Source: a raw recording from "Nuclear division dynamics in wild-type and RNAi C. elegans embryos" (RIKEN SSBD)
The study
A collection of 3D time-lapse DIC recordings of early C. elegans embryos, either wild type (N2) or with one gene silenced by RNAi, made to measure nuclear division dynamics.

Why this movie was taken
It is one recording of many, and nobody chose it for what it shows, so it may be uneventful. It shows one embryo after RNAi of mel-28 (C38D4.3). Imaging is label-free DIC: there is no fluorescent marker, and grey levels reflect optical relief, not the amount of any molecule. The six panels are six focal planes of the same embryo, 3.5 µm apart, in reading order (left to right, top row then bottom row), so a nucleus can pass from one panel to the next. Scale 0.158 µm per pixel. Anterior is not marked. There are 180 frames, 40 s apart, from 0 to 119.3 min; time since fertilisation is not recorded, so time 0 is only the start of filming. Each frame was shrunk and divided by its median brightness, so overall brightness changes cannot be compared between frames. 29 frames are missing from this copy and appear black; these are gaps in the file, not events in the embryo.

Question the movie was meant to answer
In an embryo with mel-28 silenced, when and where do nuclei become visible, move and divide, if they do?

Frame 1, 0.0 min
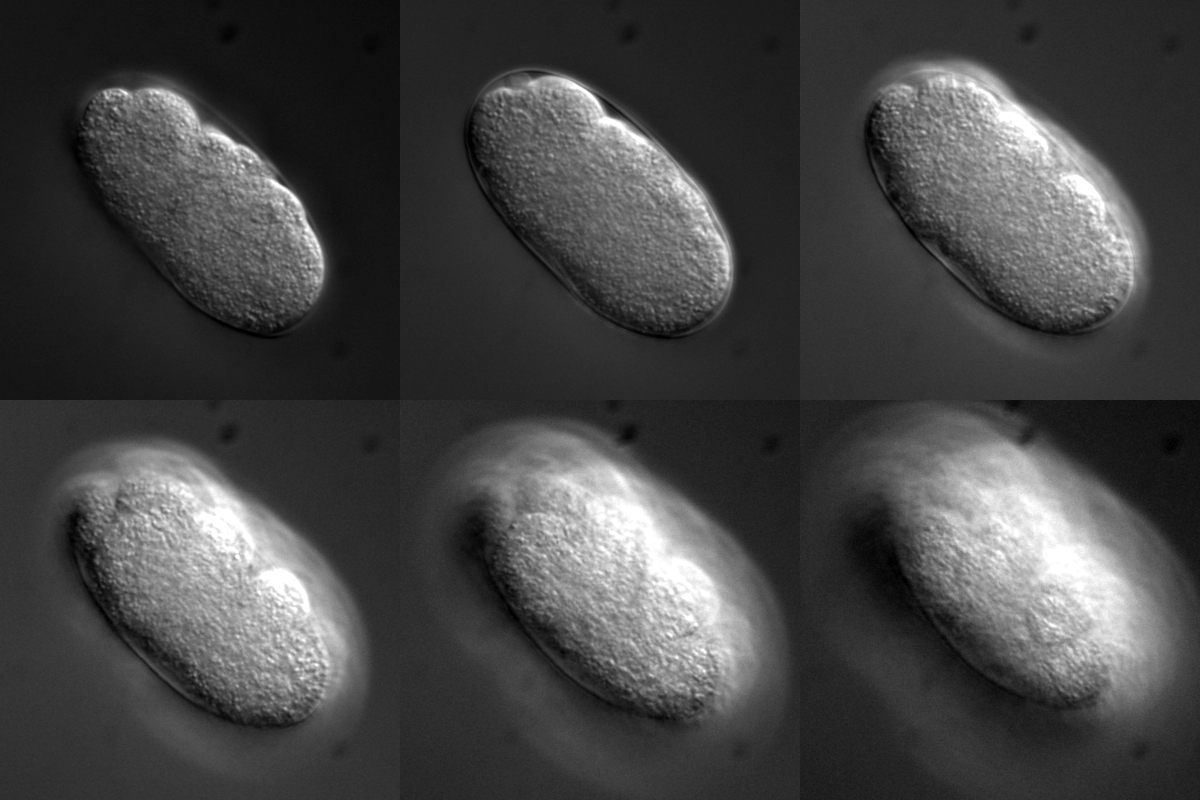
This is a newly fertilised C. elegans egg, a single cell inside its eggshell. Yolk granules and other organelles give its cytoplasm the rough DIC texture; nuclei exclude them and normally appear as smooth round clearings. After meiosis, the egg and sperm chromatin each build an envelope. The actomyosin cortex ruffles while the sperm centrosome helps set the posterior pole, then the pronuclei swell, meet along microtubules and enter the first mitosis.

RNAi here depletes MEL-28, the worm ELYS. From other work, this protein binds chromatin and recruits nucleoporins to build pores into the re-forming envelope, and also contributes to spindle function. Without it, pronuclei typically stay small or hard to see because they cannot import protein and swell, and chromosomes segregate poorly. The test is whether clear nuclei form and whether the cell cycle and cleavage continue without them.

Now the embryo is probably in the ruffling phase before first mitosis: several deep clefts and lobes indent the cortex along one side and near one end, but none crosses the cell. No convincing pronucleus clears the granules in any plane. That fits MEL-28 loss, but also an embryo too young for pronuclei to have swollen. Polarity cannot yet be assigned.

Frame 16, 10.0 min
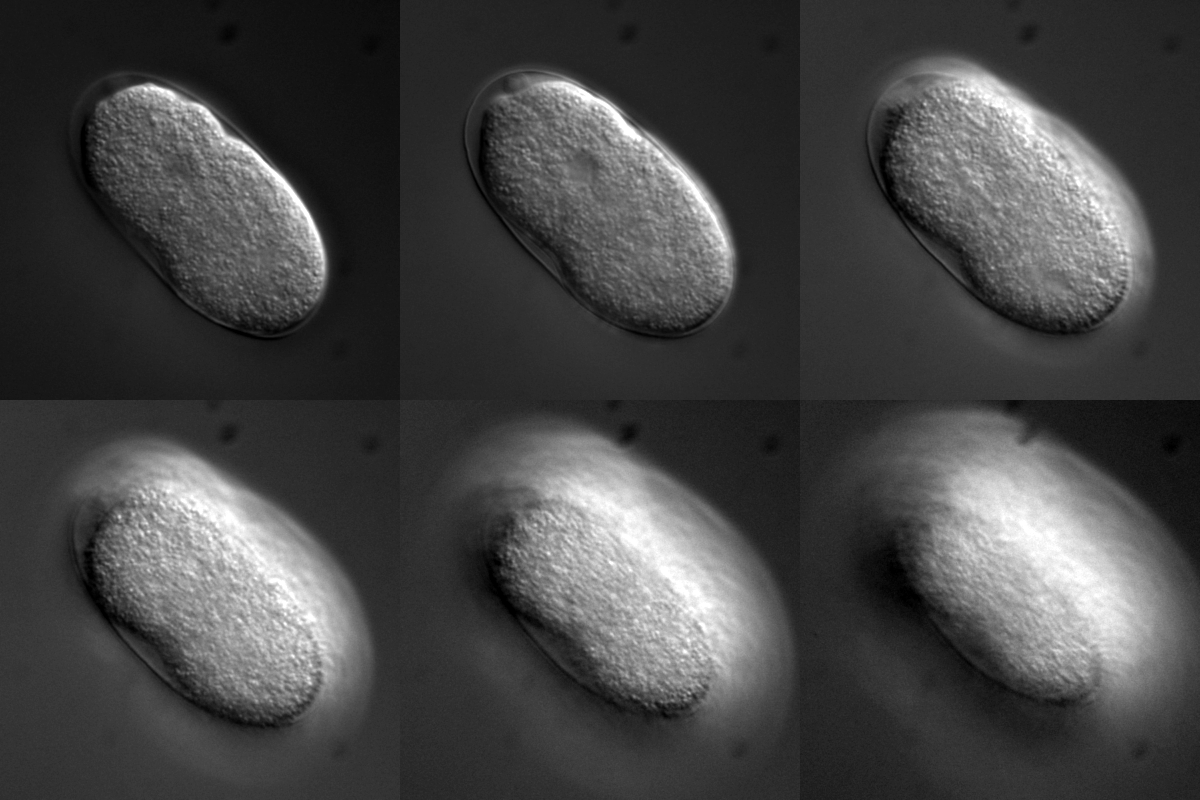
The embryo is running pseudocleavage: its actomyosin cortex gathers the scattered ruffles into one transient constriction, then relaxes it. Opposing indentations near mid-length come and go from about 1.3 min and are deep between about 5 and 9 min. By 10 min they are shallower, and no membrane has divided the cell.

In normal zygotes, a cue from the sperm centrosome drives cortical flow away from the future posterior and quiets contractions there. One end here becomes smooth while the other keeps ruffling up to 10 min, so the smooth end is probably posterior. If so, this polarity machinery is working despite the RNAi. The ruffling end is starting to round and draw back from the eggshell at 10 min.

A small, faint clearing, only a few micrometres across, shows near the presumed anterior end from about 6.7 min, one plane below the top. By 10 min it has moved about 9 µm toward the middle, most of it in the last two minutes. It may be a poorly swollen maternal pronucleus beginning to migrate, or a granule-free region around microtubules. Wild-type pronuclei are normally large and obvious by this stage, so their absence now favours a MEL-28 defect over simple youth.

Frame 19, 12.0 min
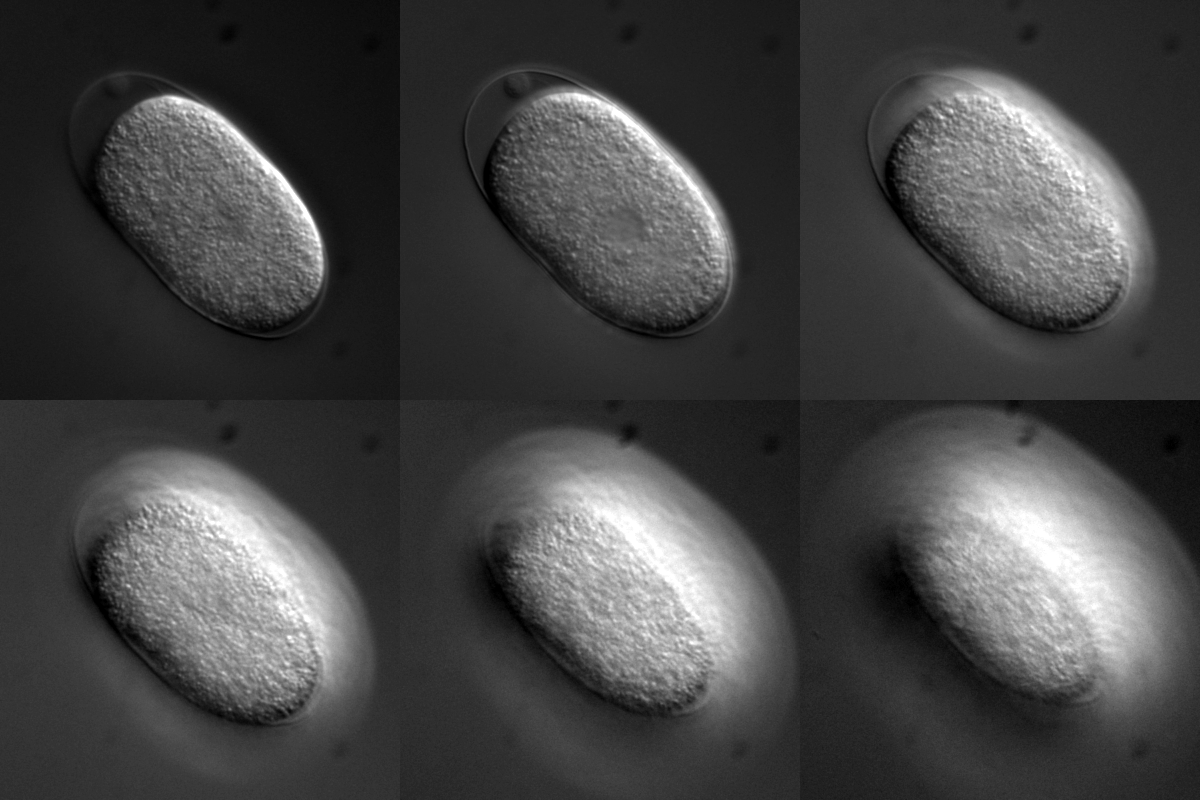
The maternal pronucleus is probably migrating to meet the sperm pronucleus. The small clearing from the anterior half travels about 9-10 µm toward the presumed posterior between 10 and 11.3 min, then nearly stops just posterior of the cell's centre. In wild type, dynein draws the maternal pronucleus along sperm-aster microtubules in a similar quick final run. This favours a poorly swollen pronucleus over a chance granule-free patch, and suggests that aster-based transport works even if nuclear import fails. A vague smooth area in the posterior half, seen from 10 min, may mark the sperm aster or pronucleus, but I cannot resolve two nuclei meeting.

The pseudocleavage furrow has relaxed by about 11.3 min, leaving one smooth-sided cell. The anterior end has drawn further from the eggshell, exposing a small round body that is probably a polar body. Polar bodies usually lie at the anterior, so this supports the polarity assignment.

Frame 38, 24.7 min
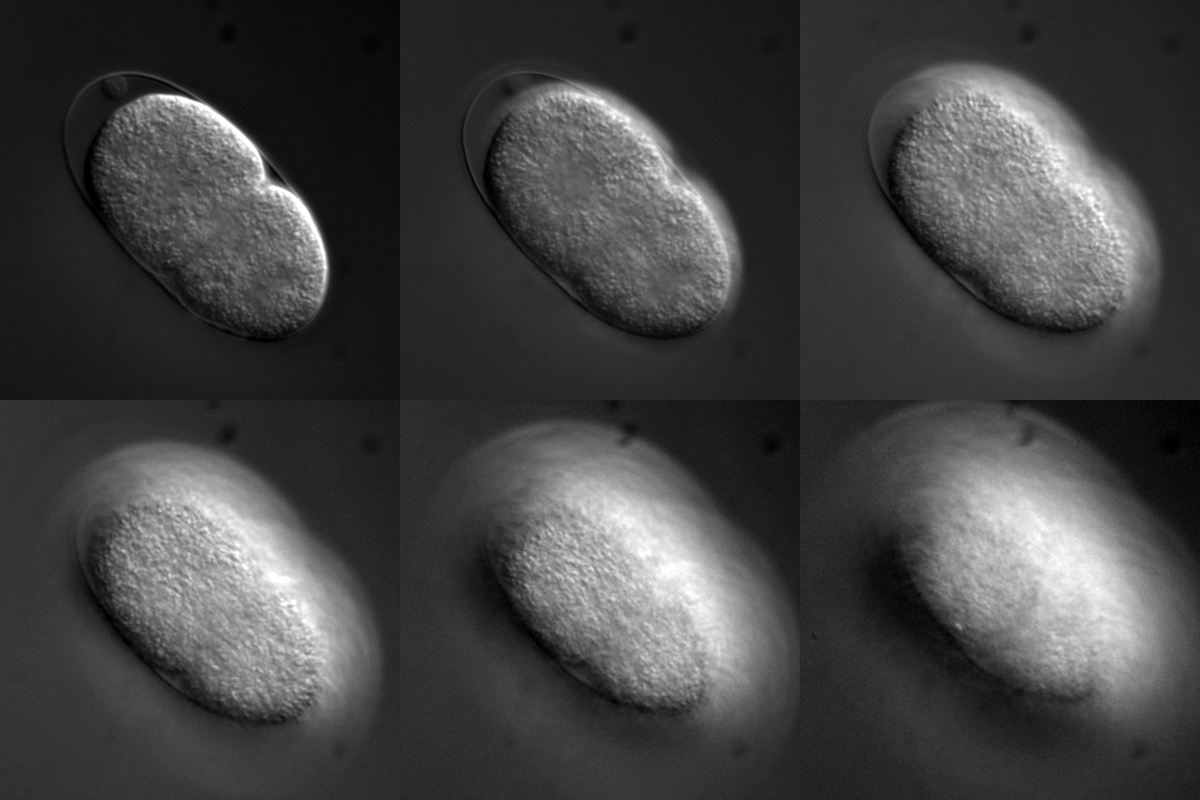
The zygote is now carrying out its first cytokinesis, so the cell cycle and cleavage signals run on even though no clear nucleus ever formed. From about 14 min the small clearing blurs into a larger, vague smooth zone near the cell's centre, probably as the poorly formed pronuclei enter mitosis and microtubules push granules aside. By about 20-21 min smooth zones lie in both the anterior and posterior halves, and they are further apart at 24.7 min. They are probably the asters separating along the long axis in anaphase, though neither spindle nor chromosomes can be resolved.

The cortex is still smooth at 20.7 min and barely dented at 22.0 min. At 23.3 min an actomyosin ring, positioned by the asters and midzone in normal embryos, is clearly cutting in, and by 24.7 min it is deep on one side and shallow opposite. The furrow sits slightly posterior of centre, leaving a larger anterior part, as expected if polarity works. Cleavage is not complete, and neither half shows a round re-forming nucleus. At this stage that could simply be early; the next minutes will test it.

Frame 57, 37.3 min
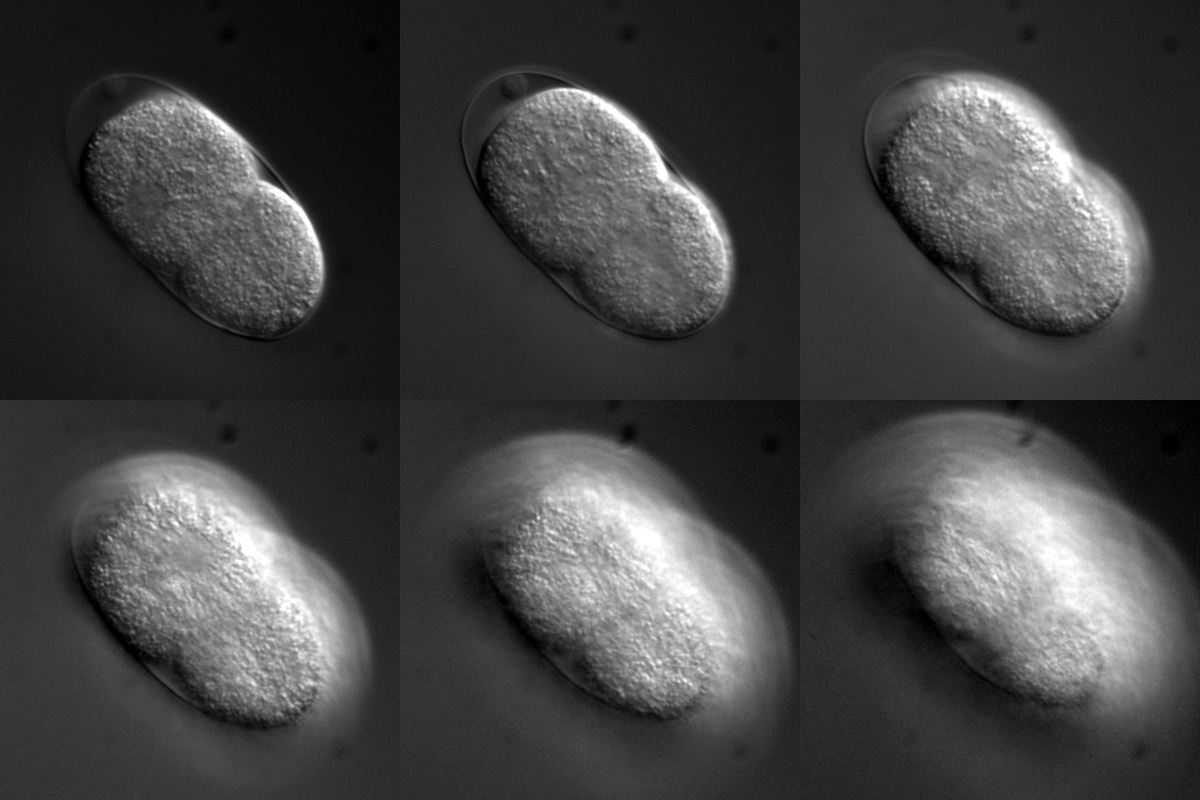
The zygote completes its first cleavage, making a larger anterior cell (AB) and a smaller posterior cell (P1). The furrow, at first mostly one-sided, meets an indentation from the opposite side, and a continuous boundary crosses the upper planes by 25.3-26.7 min. The cleft persists through 37.3 min, unlike the pseudocleavage furrow. The unequal division supports working polarity and spindle placement.

The daughters should then rebuild nuclei. In wild-type two-cell embryos, a large, crisp nucleus fills the middle of each cell within minutes, but here no plane shows one, so "too early" is no longer a good explanation. MEL-28 loss probably leaves envelopes short of pores, so nuclei cannot import protein and swell. Missegregated chromatin could contribute.

By 35-37 min broad, ill-defined smooth zones spread through AB, and less clearly P1, while the surrounding granules look coarser. These are probably growing asters or early spindles, suggesting the next mitosis is approaching, but neither cell has a new furrow yet.

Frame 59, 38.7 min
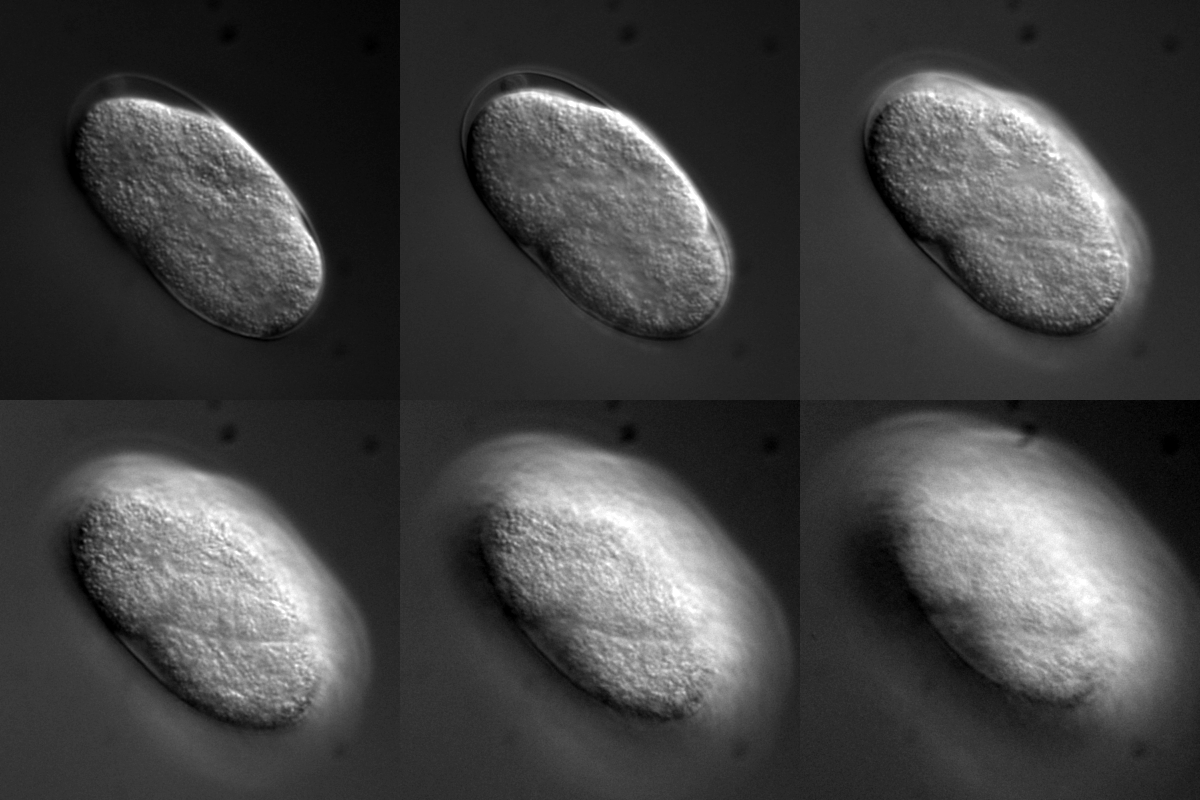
AB is probably entering anaphase, as its elongating spindle stretches the cell. Within 80 s AB changes from a rounded lobe to a long, skewed one: one end pushes into the space at the anterior end of the eggshell, and the opposite side bulges toward P1, nearly filling the cleft there. In wild type, AB's spindle begins across the embryo, then skews as the lengthening cell meets the shell. Vague elongated smooth areas in AB fit spindle poles clearing granules, but neither poles nor chromosomes can be resolved. A cortical contraction could also reshape AB this fast.

The shrinking cleft does not mean that first cleavage has failed, because an oblique boundary still separates AB from P1 in the middle and deeper planes. AB's outer margin flattens and dents slightly, perhaps where a furrow will form, but nothing yet divides it. P1 remains compact, consistent with its normally later division. Still no round nucleus appears, so the second cycle also seems to proceed without visible nuclear rebuilding.

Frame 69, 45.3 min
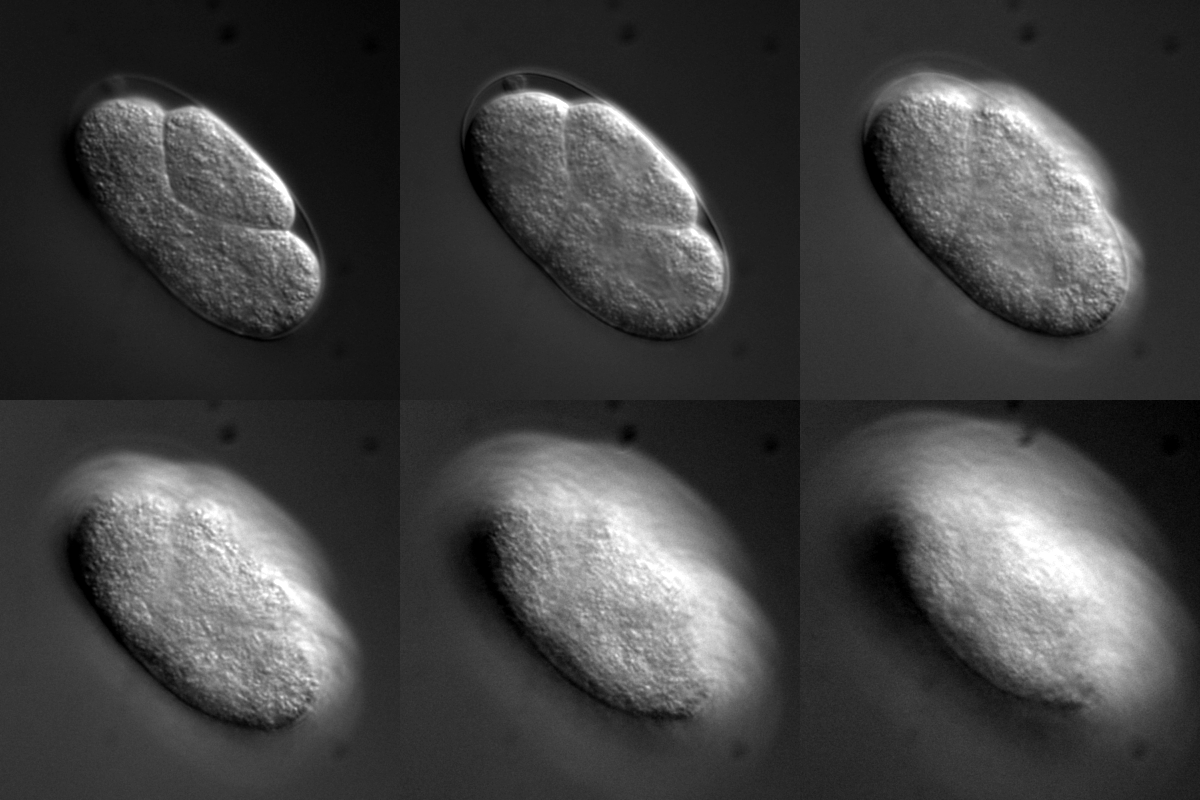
AB divides into ABa, at the anterior end, and ABp, beside it along one flank, so the stretching at 38.7 min was indeed anaphase rather than a passing contraction. The furrow cuts in from AB's outer margin by 40.0 min, and by 40.7 min a boundary crosses the cell in the upper planes. ABp's side is probably the future dorsal side.

The cells then press together: the cleft on the opposite flank closes between about 42 and 44 min. By 45.3 min ABa and P1 look continuous in the top plane, but faint borders one plane deeper suggest a tilted contact. Partial furrow regression remains possible.

P1 has no furrow more than 5 min after AB's appeared. Wild-type P1 usually follows within 2-3 min, so P1 seems delayed, perhaps through a checkpoint sensing damaged or poorly replicated DNA. No cell shows a clear round nucleus, although ABa and ABp have only just formed.

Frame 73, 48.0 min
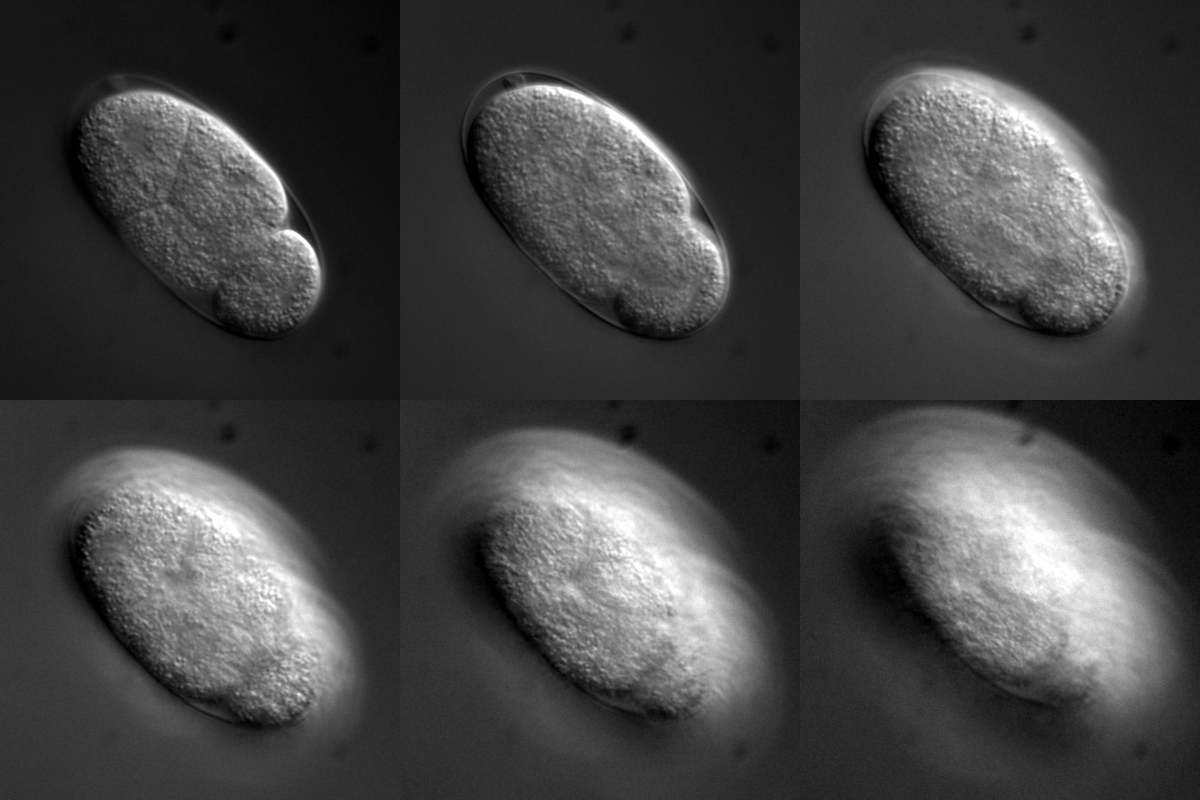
P1 is now dividing into EMS and P2, its germline daughter, at the posterior end. P1 lengthens along the ventral flank by 46.0-46.7 min while its border with ABp shifts, probably as its anaphase spindle elongates. Between 46.7 and 48.0 min a furrow cuts sharply into the ventral side, rounding off a small posterior lobe opposite the existing ABp cleft. A complete EMS-P2 boundary is not yet visible.

The furrow appears about 7-8 min after AB's, against 2-3 min in wild type. That lengthened delay fits the replication or DNA-damage checkpoint acting more strongly in P1, although this movie cannot identify the cause. The late, unequal division suggests that cortical polarity still places the spindle posteriorly.

A curved border between ABa and P1 in the middle planes at 46.0-46.7 min makes furrow regression there less likely. The ABp-EMS border then blurs, probably as the cells overlap. ABa has a vague smooth zone, but no cell has built a clear round nucleus.

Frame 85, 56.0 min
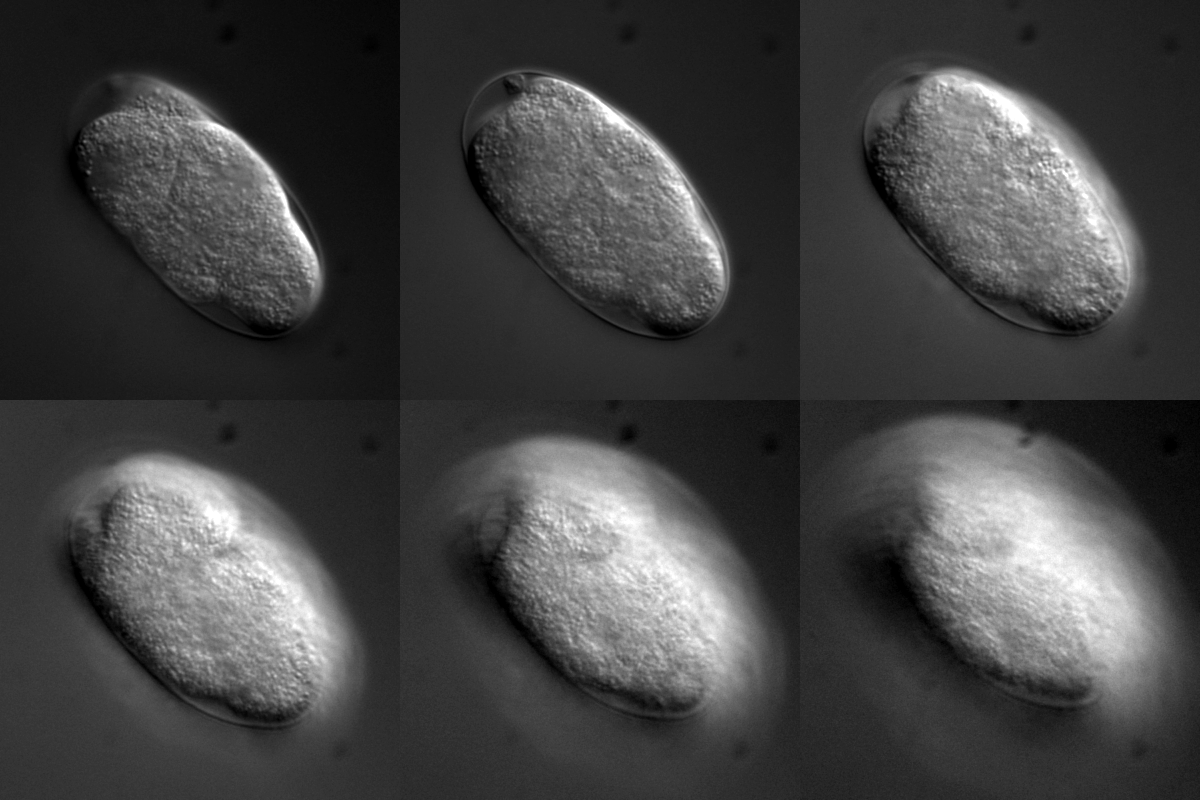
P1's cleavage leaves EMS along the ventral flank and P2 at the posterior end. At 49.3 min the ventral furrow meets a rounded P2, and at 49.3-50.7 min a border crosses the posterior end in deeper planes. EMS then shows as a wedge beside P2, while the clefts around P2 shallow as the cells spread against one another. In normal embryos, cadherin adhesion and cortical relaxation drive such compaction after cytokinesis.

ABa and ABp are probably now dividing, about 16 min after AB's furrow. Between 53.3 and 56.0 min, the anterior cell withdraws from the shell tip in the top plane while a lobe bulges anteriorly below it, with a sharp dorsal notch in the middle planes. In wild type these spindles lie left-right, roughly along our focal axis, then skew, so a furrow would be seen edge-on poorly. Contraction without cleavage remains possible.

No clear round nucleus appeared in any cell before this reshaping, so nuclear rebuilding still seems to fail.

